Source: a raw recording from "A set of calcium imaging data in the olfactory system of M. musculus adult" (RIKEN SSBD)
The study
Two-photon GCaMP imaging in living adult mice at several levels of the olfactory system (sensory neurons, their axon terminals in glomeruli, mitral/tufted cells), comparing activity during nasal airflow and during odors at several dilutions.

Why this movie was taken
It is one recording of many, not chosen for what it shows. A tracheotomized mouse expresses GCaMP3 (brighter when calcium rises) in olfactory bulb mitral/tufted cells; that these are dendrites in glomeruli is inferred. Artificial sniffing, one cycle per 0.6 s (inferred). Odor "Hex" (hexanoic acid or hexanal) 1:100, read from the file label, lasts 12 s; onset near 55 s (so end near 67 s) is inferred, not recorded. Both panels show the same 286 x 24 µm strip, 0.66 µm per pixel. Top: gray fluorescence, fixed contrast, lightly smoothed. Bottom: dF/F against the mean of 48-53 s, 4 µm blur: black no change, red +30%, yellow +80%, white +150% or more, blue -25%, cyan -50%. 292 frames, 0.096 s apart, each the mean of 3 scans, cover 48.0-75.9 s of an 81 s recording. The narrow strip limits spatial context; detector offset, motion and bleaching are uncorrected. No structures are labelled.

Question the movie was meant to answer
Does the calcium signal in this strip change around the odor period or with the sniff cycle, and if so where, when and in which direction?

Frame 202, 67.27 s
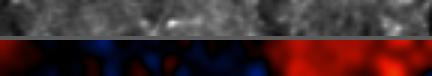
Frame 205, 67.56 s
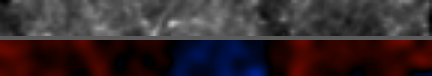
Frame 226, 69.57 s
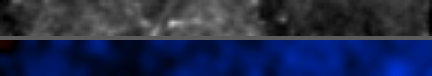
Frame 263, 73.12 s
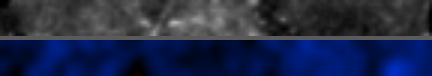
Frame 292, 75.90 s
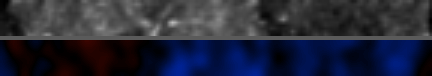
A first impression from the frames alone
The post-odor low is a mirror image of the odor response inside one territory. The far-side spot is strongest during odor (about +140% at peak, +60-70% late) and lowest afterward (about -14 to -18%). The band along the gap, also above the centre during odor, is among the lowest places in several later frames (70.24, 71.87, 75.04 s). The notes report the spot but not this matching pattern. If depth follows previous activity dendrite by dendrite, the low level is set locally and is not only a uniform loss of input to the whole glomerulus. Inference: local after-effects of calcium load could contribute, such as strong extrusion, or acidification by calcium pumps that exchange protons, since GCaMP fluorescence is known to fall with acid pH. The low level and the lost beat might then have different causes. A simpler reading is that these places contain more responsive indicator over less static background, which scales rises and falls alike.

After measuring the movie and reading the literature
Post-odor dimming mostly follows each spot's pre-odor responsiveness
After a 12-second smell, the parts of one patch of mouse olfactory bulb that brightened most also dimmed most in all four recordings, and in three of the four this is explained by how strongly those parts already reported activity before the smell, while the fourth fits the size of the smell response better.

Two things limit this reading. No calcium-insensitive or pH reporter, air-only trial or detector offset is available, and one of the four recordings goes against it.

What is seen: the patch beyond the gap beats weakly with each artificial sniff, brightens strongly during the odor, then falls below its starting level and loses most of its beat. Inside it, the far spot and the band along the gap are the brightest during odor and the lowest afterward: -14.3% and -11.5% against -9.6% in the centre. The spot is below the centre in 83, 84, 84 and 81 of 84 post-odor frames. Depth correlates with odor rise at 0.64-0.87 in 4 of 4 recordings, well above a shifted-map null. All four appear to show one strip and one odor, so this is one site.

Does the low follow each dendrite's earlier odor load? In 3 of 4 recordings it does not need to. A pixel's gain before any odor, measured in the other recordings, explains 78-85% of the depth pattern in those three, and odor rise adds at most 2 points. In the fourth, rise explains 78% and gain 60%. That exception is not just misalignment, because its own pre-odor gain leaves it too. An injection test shows that the method sees a load-driven share of 30% or more in these data but can miss 10-20%, so a small local after-effect stays open. Gain, rise and resting brightness overlap strongly; resting brightness alone explains 62-74%.

The averaging and display could shape the picture. Each frame averages three scans, dF/F divides by fluorescence plus an unsubtracted floor, and smoothing links neighbouring pixels. The raw-dF result survives on 2x2-binned data without extra smoothing, but the dF/F contrast does not keep its size: spot/centre falls from 1.5 to 1.1 under a smaller assumed floor. Block-mean shifts are below 0.35 pixel. The baseline uses only 48-55 s; in one recording it was falling.

The best account, at about 70%, is a mainly shared loss of activity seen through unequal pixels. The beat falls to 25-34% here and to 56-87% in the neighbours. The cause of the loss, and whether gain means more indicator or more excitable dendrite, are untested. A uniform pH contribution is not excluded.

Inverted post-odor patterns across mouse glomeruli are already published (PMC13066794). What is left is a within-territory detail at one site. The source paper could not be read.

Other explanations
1) Local after-effect of each dendrite's own odor load (extrusion, acidification): about 12% as main contributor; a 10-20% share is not excluded. For: _12, where rise beats gain (beta 0.70 vs 0.25), and where own-movie gain, free of alignment error, also leaves a disattenuated partial of 0.63; _11 partial 0.29; early rise alone explains 61-81%. Against: main and _15 partials -0.40 and -0.56; trial-to-trial rise deviations do not consistently predict depth deviations (r -0.07, 0.33, -0.40, 0.39); neighbours' depth follows gain (r 0.53-0.83) more than rise in 7 of 8.
2) Static brightness (F0) or a uniform multiplicative dimming, such as a shared pH fall: about 15% as main source of the low, and a real share of the map. F0 alone explains 66, 62, 74 and 69% of depth, and keeps beta 0.08-0.58 beside gain; with a near-zero floor the fractional drop becomes nearly uniform. It would not alone remove two thirds to three quarters of the beat (inference).
3) Display scaling (floor plus static background): inflates the spot-centre contrast in dF/F by an unknown amount; the raw-dF mirror does not depend on it.
4) Motion, focus, bleaching: under 3%.
5) Only the missing sniff beat, no tonic loss: not favoured. The floor predicted from beat and off-decay (T3 0.123, 0.133, 0.108, 0.099) lies above the observed level (0.099, 0.108, 0.095, 0.079) in 4 of 4; crude, decay constant 0.33-0.67 s.

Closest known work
Nearest: PMC13066794 (passages opened). Mouse mitral/tufted glomerular dendrites, two-photon GCaMP6f, and locust neurons: post-odor patterns are anticorrelated with odor patterns and persist for seconds. Same: inverted post-odor state in the same compartment. Differs: the pattern is across many glomeruli, each pooled. Left as new here: only that the low is uneven inside one territory and, in 3 of 4 recordings, follows pre-odor gain.
PMC8059884 (passages opened): suppressed mitral/tufted calcium usually accompanies reduced glutamate input; no within-glomerulus post-odor map in passages read.
PMC13116878 (passages opened): basal glomerular activity depends partly on airflow-driven sensory input, so a fall below baseline is possible; different indicator, awake.
PMC6597857 (passages opened): detecting suppression depends on baseline activity; sister tufted cells vary in timing.
PMC4585128 (keyword search of the text found no match; abstract opening): habituation after 30 s odor.
PMC4282566 (passages opened): pump-linked acidification in fly terminals, pH recovery about 11 s; other cell, other dye.
PMC6175855 (passages opened): glomerular neuropil calcium, no matching pattern in passages read.

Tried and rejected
Motion, drift, bleaching, saturation and repeated frames. Shared-baseline correlation was avoided by disjoint sniff sets. A check failed on syntax, rerun as a check. Poor alignment as the reason for the exception in _12 was considered and not accepted: own-movie gain shows it too. Spot vs centre ROIs do not decide: spot/centre ratio of depth per pre-odor beat is 0.99, 1.06, 0.90, 0.97 and of depth per late rise 1.02, 1.11, 1.24, 1.06, both near one. In _12 depth/rise is as uniform as depth/gain (CV 0.14 vs 0.16) and depth/gain falls with gain, r -0.31. Rank-one SVD (99%) is dominated by the odor response and is not decisive. Few independent points exist after smoothing, so no pixel p-values are given.

